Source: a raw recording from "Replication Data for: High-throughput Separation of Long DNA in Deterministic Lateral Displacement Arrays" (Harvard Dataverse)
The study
The authors pump purified DNA of different lengths through PDMS micropillar arrays (deterministic lateral displacement). Each pillar row is shifted slightly (1/50 of the pitch), so particles may either follow the flow or be pushed sideways by the pillars. They vary DNA length, concentration and pressure. There are no cells or enzymes; motion is passive transport.

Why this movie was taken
It is one of a series recording where DNA sits across the array at different pressures and concentrations. Here phage T4 DNA (166 kbp, 2.3 µg/mL, the lower concentration) in 5x TE with 3% beta-mercaptoethanol and Pluronic is driven at 20 mbar (mean gap speed about 110 µm/s). The view is the outlet region; sample enters the array along one side, beside DNA-free buffer. Flow is inferred to run bottom to top. Grey is widefield fluorescence of YOYO-stained DNA; pillars are unstained (pitch about 18 µm, gaps 2.8 µm). 10x, 1.6 µm/pixel; 220 consecutive frames, 101.7 ms apart, from 48.84 to 71.12 s of a 120 s recording. With 100 ms exposures, moving DNA is blurred and apparent motion may be aliased. When flow started is unknown.

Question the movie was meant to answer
How is this DNA distributed across the array at the outlet at this pressure, and is that distribution steady over time?

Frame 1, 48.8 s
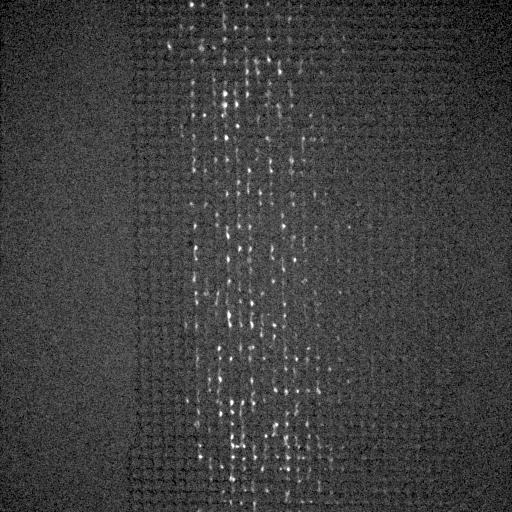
The system is purified phage T4 DNA, long flexible coils carried passively by pressure-driven buffer through a pillar array. A 166 kbp coil is probably micrometres across, comparable to the 2.8 µm gaps, but soft enough to stretch and deform. Rigid particles above a critical size, roughly 0.6 µm by the standard empirical estimate for this geometry, are bumped along the tilted pillar lines, while smaller ones stay with the flow. The experiment asks which sideways positions T4 DNA occupies at the outlet at low concentration and 20 mbar, and whether they hold steady. At 2.3 µg/mL the coils probably overlap little, so each should travel largely independently.

At this moment DNA occupies a band about a dozen lanes wide, separated from the nearer array edge by several almost empty lanes. It thins gradually across the other side, leaving much of the array nearly DNA-free. Within the band, DNA is sparse and patchy, as separate spots and short streaks confined to the lanes between pillars. Spots recurring at about one pillar spacing probably mark where coils slow between gaps. Even at the listed gap speed a coil covers only about 0.6 pitch per exposure, so streaks crossing several rows are probably stretched coils or several in file. The lanes lean slightly, by about the designed 1 in 50, consistent with DNA following the pillar tilt, but one frame cannot establish displacement or steadiness.

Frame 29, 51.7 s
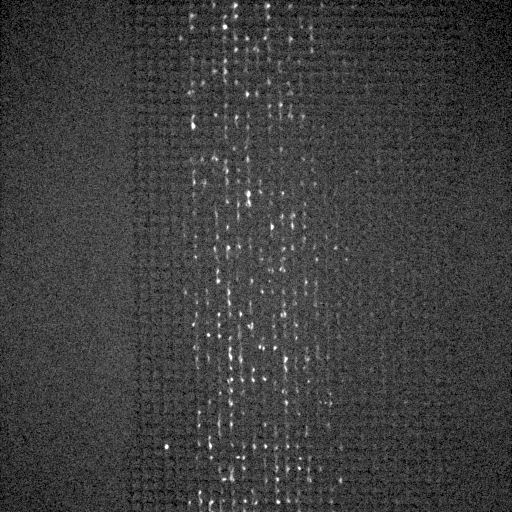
The array keeps DNA within the same outer limits while the molecules themselves are replaced, so the lateral distribution changes little over these 3 s. The near boundary of the band stays sharp and its far side still tapers gradually.

DNA moves along the inferred flow direction, toward the outlet. A bright particle in the almost empty lanes leaves the view at about 50 µm/s. A similar one, one lane farther out, enters upstream at about 63 µm/s. Within the band, a row of coils spanning several lanes moves at a similar rate. That is plausible for passive carriage, fast through gaps and slow between them.

A few coils in the upstream rows do change lane. Each lingers about a second in the slow space between two successive pillars and creeps toward the next lane, always away from the near edge. That is the sense in which the flow crosses the tilted lanes, and the opposite of bumping, so not all DNA is held strictly along the pillar tilt.

Sparse and dense stretches also travel downstream across lanes, so the patchiness is probably uneven supply. The isolated particles may be compact clumps displaced farther than most coils.

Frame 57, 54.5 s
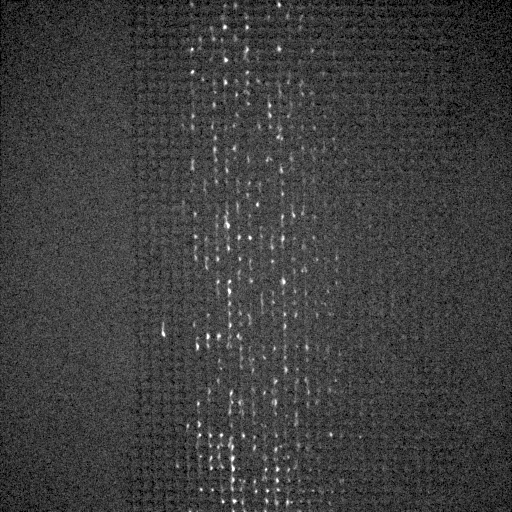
The array holds the outer limits of the DNA band steady while molecules pass through it: the band has the same abrupt near edge and tapering far side, though individual coils have been replaced.

The isolated bright particle outside that edge can be followed for about ten pillar rows, at close to 65 µm/s. It stays in one lane and drifts with the pillar tilt, as a bumped particle should. That is not proof, because a flow-following particle would switch lanes only about once per 50 rows. It alternates between a compact spot and a streak with a bright trailing end, probably slowing between gaps and accelerating through them. Motion blur and real stretching cannot be separated here, so whether it is a clump or a single large coil remains open.

A few bright coils at the band edge advance nearly level with it, so neighbouring lanes carry DNA at similar speeds. A denser patch is entering upstream behind a sparser stretch, again consistent with uneven supply.

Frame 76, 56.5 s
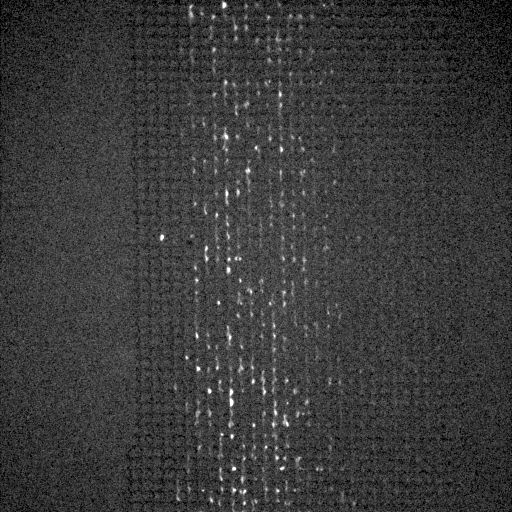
The array still delivers DNA between the same lateral limits while its molecules move on. The denser stretch that was entering upstream has moved into view, filling more of the band without widening it, as expected if supply varies in time but the pillars set the outer limits.

The DNA does not all travel at one speed, which refines my earlier note that neighbouring lanes match. The isolated bright particle now advances about nine rows, near 83 µm/s, faster than its earlier 65 µm/s, without leaving its lane. Of the coils that were almost level with it, the one in the edge lane covers only about six rows, near 58 µm/s, and the one in the next lane about eight, near 74 µm/s. The edge coil spreads from a compact spot into a streak over two or more rows as it falls behind, so perhaps it is stretching or catching on pillars while the particle samples faster streamlines; the frames cannot separate these.

Dim coils in the lane just outside the edge also stay in lane and follow the tilt, so the near boundary is steep but not perfectly sharp.

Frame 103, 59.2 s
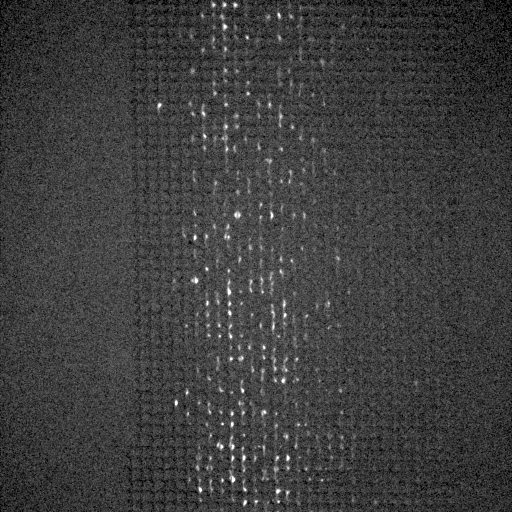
The pillar array keeps the outer limits of the DNA band while almost every coil in view moves on, but the shares of individual lanes inside it are shifting. Compared with 10 s ago, the edge lane carries about a quarter less DNA, the lane beside it about twice as much, and the eighth lane about half as much again. Dense and sparse stretches slide downstream within each lane, so the change probably comes from uneven supply lane by lane. The average sideways position barely moves.

The isolated bright particle advances nearly twelve rows, close to 78 µm/s, and drifts toward the nearer array edge by about what the tilt predicts. A second molecule, one lane closer to the band, advances at only about 55–60 µm/s. It changes from a dim streak over about two rows, longer than blur should produce, to a compact bright spot. If that is one molecule, it is probably a coil stretching and recoiling, so the outer lanes need not hold only clumps.

On the opposite side, a faint coil travels alone well beyond the taper. It may have been displaced less than most, but entry position or diffusion could also explain it.

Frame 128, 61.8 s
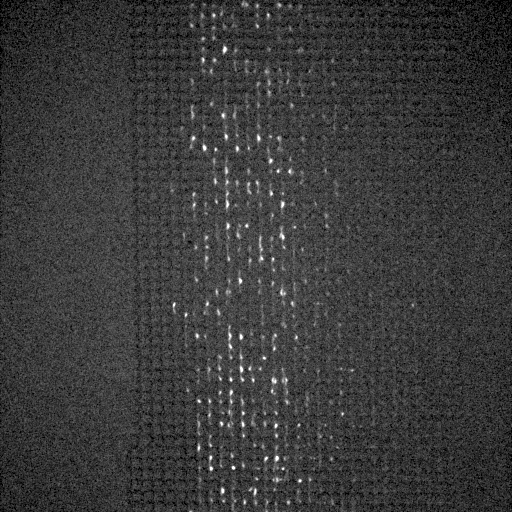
The array still carries T4 DNA between the same outer limits after 13 s, while individual molecules move at different speeds. Two bright molecules in neighbouring outer lanes show this: the outer one starts about a row behind, draws level near 60.0 s and ends slightly ahead. It averages roughly 60 µm/s and its neighbour about 50 µm/s, with neither changing lane. This supports largely independent transport; their sizes, shapes or streamlines probably differ, but the frames cannot show which.

The earlier isolated particle keeps near 70 µm/s until it reaches the downstream limit and leaves the view. It has held one lane through all of the roughly 46 rows in view, where a flow-following particle would probably have crossed once, so bumping is now the better reading for it. Beyond the far taper, the lone faint coil advances about seven rows at roughly 50 µm/s and also stays in its lane, too short a path to tell bumping from flow-following. Within the band, a sparse stretch slides downstream with dense DNA behind it, without widening the band. The eighth lane now carries nearly twice its starting share, again pointing to uneven supply.

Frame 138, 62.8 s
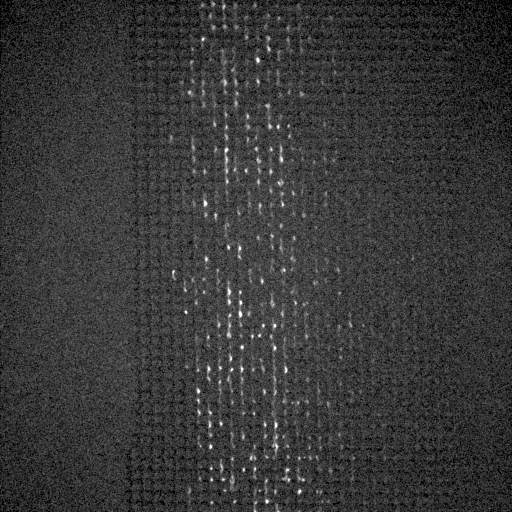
The array keeps the band's outer limits as coils continue downstream, and this second gives a better clue to why their speeds differ. Two molecules share one outer lane: the bright one advances about three rows, near 50 µm/s, while a dimmer one ahead of it covers between four and five rows, near 80 µm/s, widening their separation by more than a row. Lane choice therefore cannot be the whole explanation. Perhaps one coil rides closer to the fast mid-gap flow, while the other is slowed by stretching or grazing pillars; brightness alone cannot distinguish these.

Within the band, the leading coils of the denser stretch advance near 70 µm/s and gain about a row on the slow outer pair, so a patch should gradually smear as it travels. The lone coil beyond the taper now covers about four rows, near 75 µm/s, so my earlier 50 µm/s was not a fixed property of it. None of these molecules visibly changes lane. On the taper side, however, a bright coil in the upstream rows has left its lane and is edging through the space between two successive pillars toward the next lane away from the near edge, while others stream past it.

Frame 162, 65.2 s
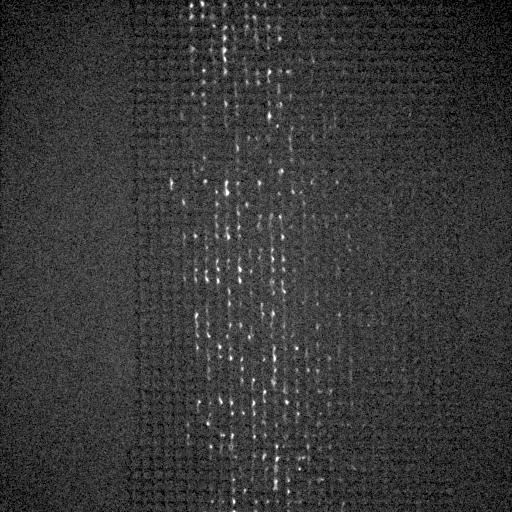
T4 molecules change speed as they travel, so the spread of speeds is not explained by fixed "fast" and "slow" coils. The bright molecule in the outer lane, which I tied to about 50 µm/s, crawls at roughly 40 µm/s at first, then averages about 70 µm/s over the last 1.2 s without leaving its lane. Its neighbour one lane inward also speeds up near the end. A coil inside the band appears to do the reverse, slowing as they accelerate, which argues against a pressure pulse driving them all.

While slowest, the outer molecule is briefly spread over most of a row, longer than blur at its average speed would produce, and later it is more compact. Perhaps it was stretched against a pillar and then released toward faster mid-gap flow; two close molecules could look similar.

The bright coil crossing lanes on the taper side completes its passage in about 2 s and moves off downstream, and a few others make the same slow crossing, also away from the near edge. A sparse stretch passes with denser DNA behind it, yet the band's edge and taper stay put, so the outer limits hold although some coils switch lanes inside them.

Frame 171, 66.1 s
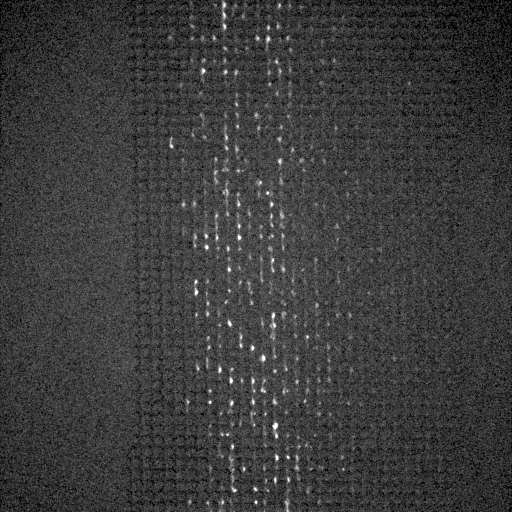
The array passes T4 DNA through without moving the band's limits: over this 0.9 s most coils advance about three to four rows, while the near edge and far taper stay in the same lanes. The bright outer-lane molecule keeps to about 70 µm/s, so its recovery from the earlier crawl lasts. A dim coil ten to eleven rows ahead in that lane no longer pulls away and loses about a row to it, which again suggests speeds that fluctuate along the path.

The bright molecule's image lengthens or hooks each time it passes a gap and is compact again between gaps. Blur along a path bending round the pillar is enough to explain that, without deformation. Inside the band, another coil briefly makes an oblique streak, leaning against the pillar tilt, yet appears to remain in its lane. A bright coil in the upstream rows does leave its lane: it creeps across the slow space between two successive pillars, away from the near edge, as the flow itself would cross.

Beyond the taper, a lone faint coil advances at about 55 µm/s, in lane. The sparse stretch moves downstream, again without shifting the band.

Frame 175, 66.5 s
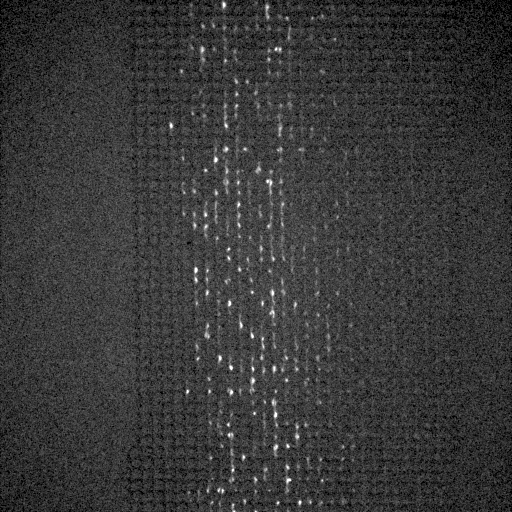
The coils advance through the array in a stop-and-go rhythm that repeats once per pillar row. The dim coil just outside the band edge shows it best: it hardly moves for the first 0.1 s, is then caught at both ends of a row within a single exposure, and ends as one compact spot a row downstream, about 45 µm/s on average. This supports slow travel in the wide spaces and quick passage through narrow gaps, although a coil briefly stretched across the gap could look the same. Several band coils also advance about one row, while others cover nearly two (around 80 µm/s), so an oblique line of coils spanning adjacent lanes only roughly holds its shape.

The outer molecule, at about 70 µm/s, goes from hook to compact spot to streak and back to compact, so the elongation returns at the next gap and is more likely blur from fast passage than lasting deformation. A bright blob in the band instead spreads over about two rows, perhaps stretching, or two coils separating. The band's edge and taper stay in the same lanes.

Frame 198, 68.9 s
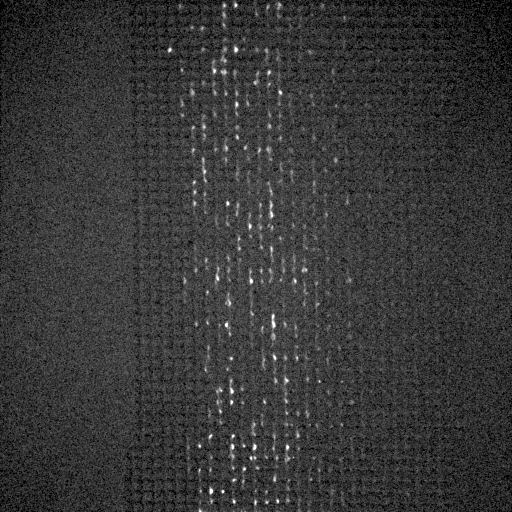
The array keeps T4 DNA between the same outer limits while individual coils speed up and slow down. The bright outer molecule covers one and a half to two rows in the first 0.4 s, then only about one row per 0.4 s (about 45 µm/s), averaging roughly 50 µm/s; its recovery to 70 µm/s was therefore temporary. It is mostly compact during this second slow phase, which weakens my idea that slowing means visible stretching against a pillar. It may instead have shifted to slower streamlines near the pillars, or be held back by contacts too small to resolve.

One lane inward, a molecule far behind advances about ten rows, near 75 µm/s, closing the distance by roughly three rows as it dims into a streak. Both drift by about the pillar tilt without changing lane.

Sparse and dense stretches continue downstream and the near edge and far taper hold, but not each lane's share. The edge lane now carries a little over half of what it did at the start, while its inner neighbour carries about two and a half times as much and the eighth lane about twice. Uneven supply remains the likeliest reason.

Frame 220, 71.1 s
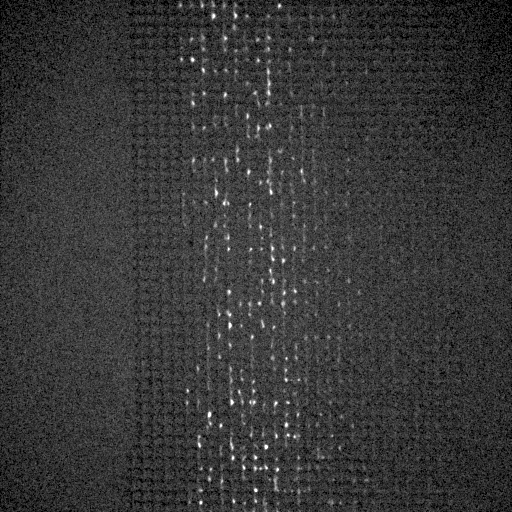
The array ends this recording passing T4 DNA between the same near edge and far taper as at the start, but not in the same lane proportions. Over 22 s the edge lane loses about a third of its DNA, its inner neighbour more than doubles and so does the eighth lane, while the average sideways position shifts by less than half a lane. The distribution is therefore steady in extent, not in its fine profile.

The bright outer molecule moves at about 60 µm/s until it leaves downstream near 70.2 s, somewhat faster than before. In the same 2 s, a bright signal in mid-band advances at roughly 80 µm/s and remains about three to four rows long. Blur at that speed covers only about half a row, so this is probably a stretched coil or several in file. If it is one coil, elongation does not necessarily mean being held back. A molecule one lane inside the outer one also spreads into a faint streak over two to three rows. Three rows is comparable to T4's contour of about 56 µm without dye, with the same ambiguity.

None of these molecules changes lane. The bright outer one held its lane through the whole view, which favours bumping for it. Elsewhere several coils still cross slowly into the next lane, away from the near edge, so the DNA does not all behave alike.

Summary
Pressure-driven buffer carries flexible T4 DNA coils through the pillar array, while the pillar geometry constrains their sideways positions. From 48.8 to 71.1 s, DNA occupies a band about a dozen lanes wide, steep on the side toward which the pillars tilt and tapering on the other. Coils are continually replaced, and sparse and dense stretches pass downstream (for example 54.5–59.2 s) without moving the band's limits. Inside it, lane shares change: the edge lane falls by about a third, while its inner neighbour and the eighth lane more than double, probably from uneven supply.

Forward motion is irregular. Coils typically average 50–80 µm/s, with pauses and jumps repeating at each row (66.1–66.5 s), as expected if flow is slow between gaps and fast within them. One outer molecule goes from about 40 to 70 µm/s by 65.2 s, then to about 45–50 and finally 60 µm/s, all within one lane.

Most followed molecules keep their lane, and isolated outer ones do so across all of the roughly 46 rows in view, which favours bumping, since a flow-following particle would cross about once per 50 rows. Others do change lane: about 90 slow crossings can be detected, each pausing about a second between successive pillars, essentially all away from the near edge.

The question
The movie answers this in part for these 22 s. At the outlet, T4 DNA forms a broad band beginning five or six lanes from the nearer array edge, with a few molecules beyond its steep side and faint ones beyond its taper. The frames at 48.8, 56.5, 62.8, 66.1 and 71.1 s show the same limits, and the average position stays within about half a lane, so the distribution is steady in extent. Its lane-by-lane profile is not, nor is the local amount; a dependable profile needs averaging over longer than 22 s. Displacement as the cause is only partly supported, because the inlet is unseen. This movie alone cannot show pressure or concentration dependence or how long the band took to form.

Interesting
1. One molecule's speed varies within a lane (62.8–70.2 s). It may shift between streamlines, deform or briefly touch pillars. The variation is fairly certain, the cause is not. Test with faster, higher-magnification tracking, compared with rigid beads and different surface coatings.

2. Lane crossings cluster in the upstream quarter of the view, near where the array's edges step by about one lane (for example 61.8–63.9 s and 65.2–66.6 s). Intermediate behaviour between bumping and flow-following is known in other arrays (PMC10043002), and array boundaries can disturb the flow (PMC11506467), so the step may push flow sideways there. The crossings are fairly certain, the cause is a guess. Test by tracking small beads and DNA across several such steps.

3. Some signals stay three to four rows long (68.9–71.1 s), near T4's contour length. Coils may stretch in the extensional flow at gaps, or several may travel in file. Confidence is low to moderate. Test with short strobed exposures and total intensity per object: one stretching coil should conserve it.

4. DNA in the taper often looks fainter, while bright particles sometimes travel beyond the steep edge (54.5–59.2 s). Sheared fragments may be displaced less and clumps more, although focus, staining, diffusion or entry position could contribute. Confidence is low. Test by outlet fractions on pulsed-field gels and deliberately sheared DNA.

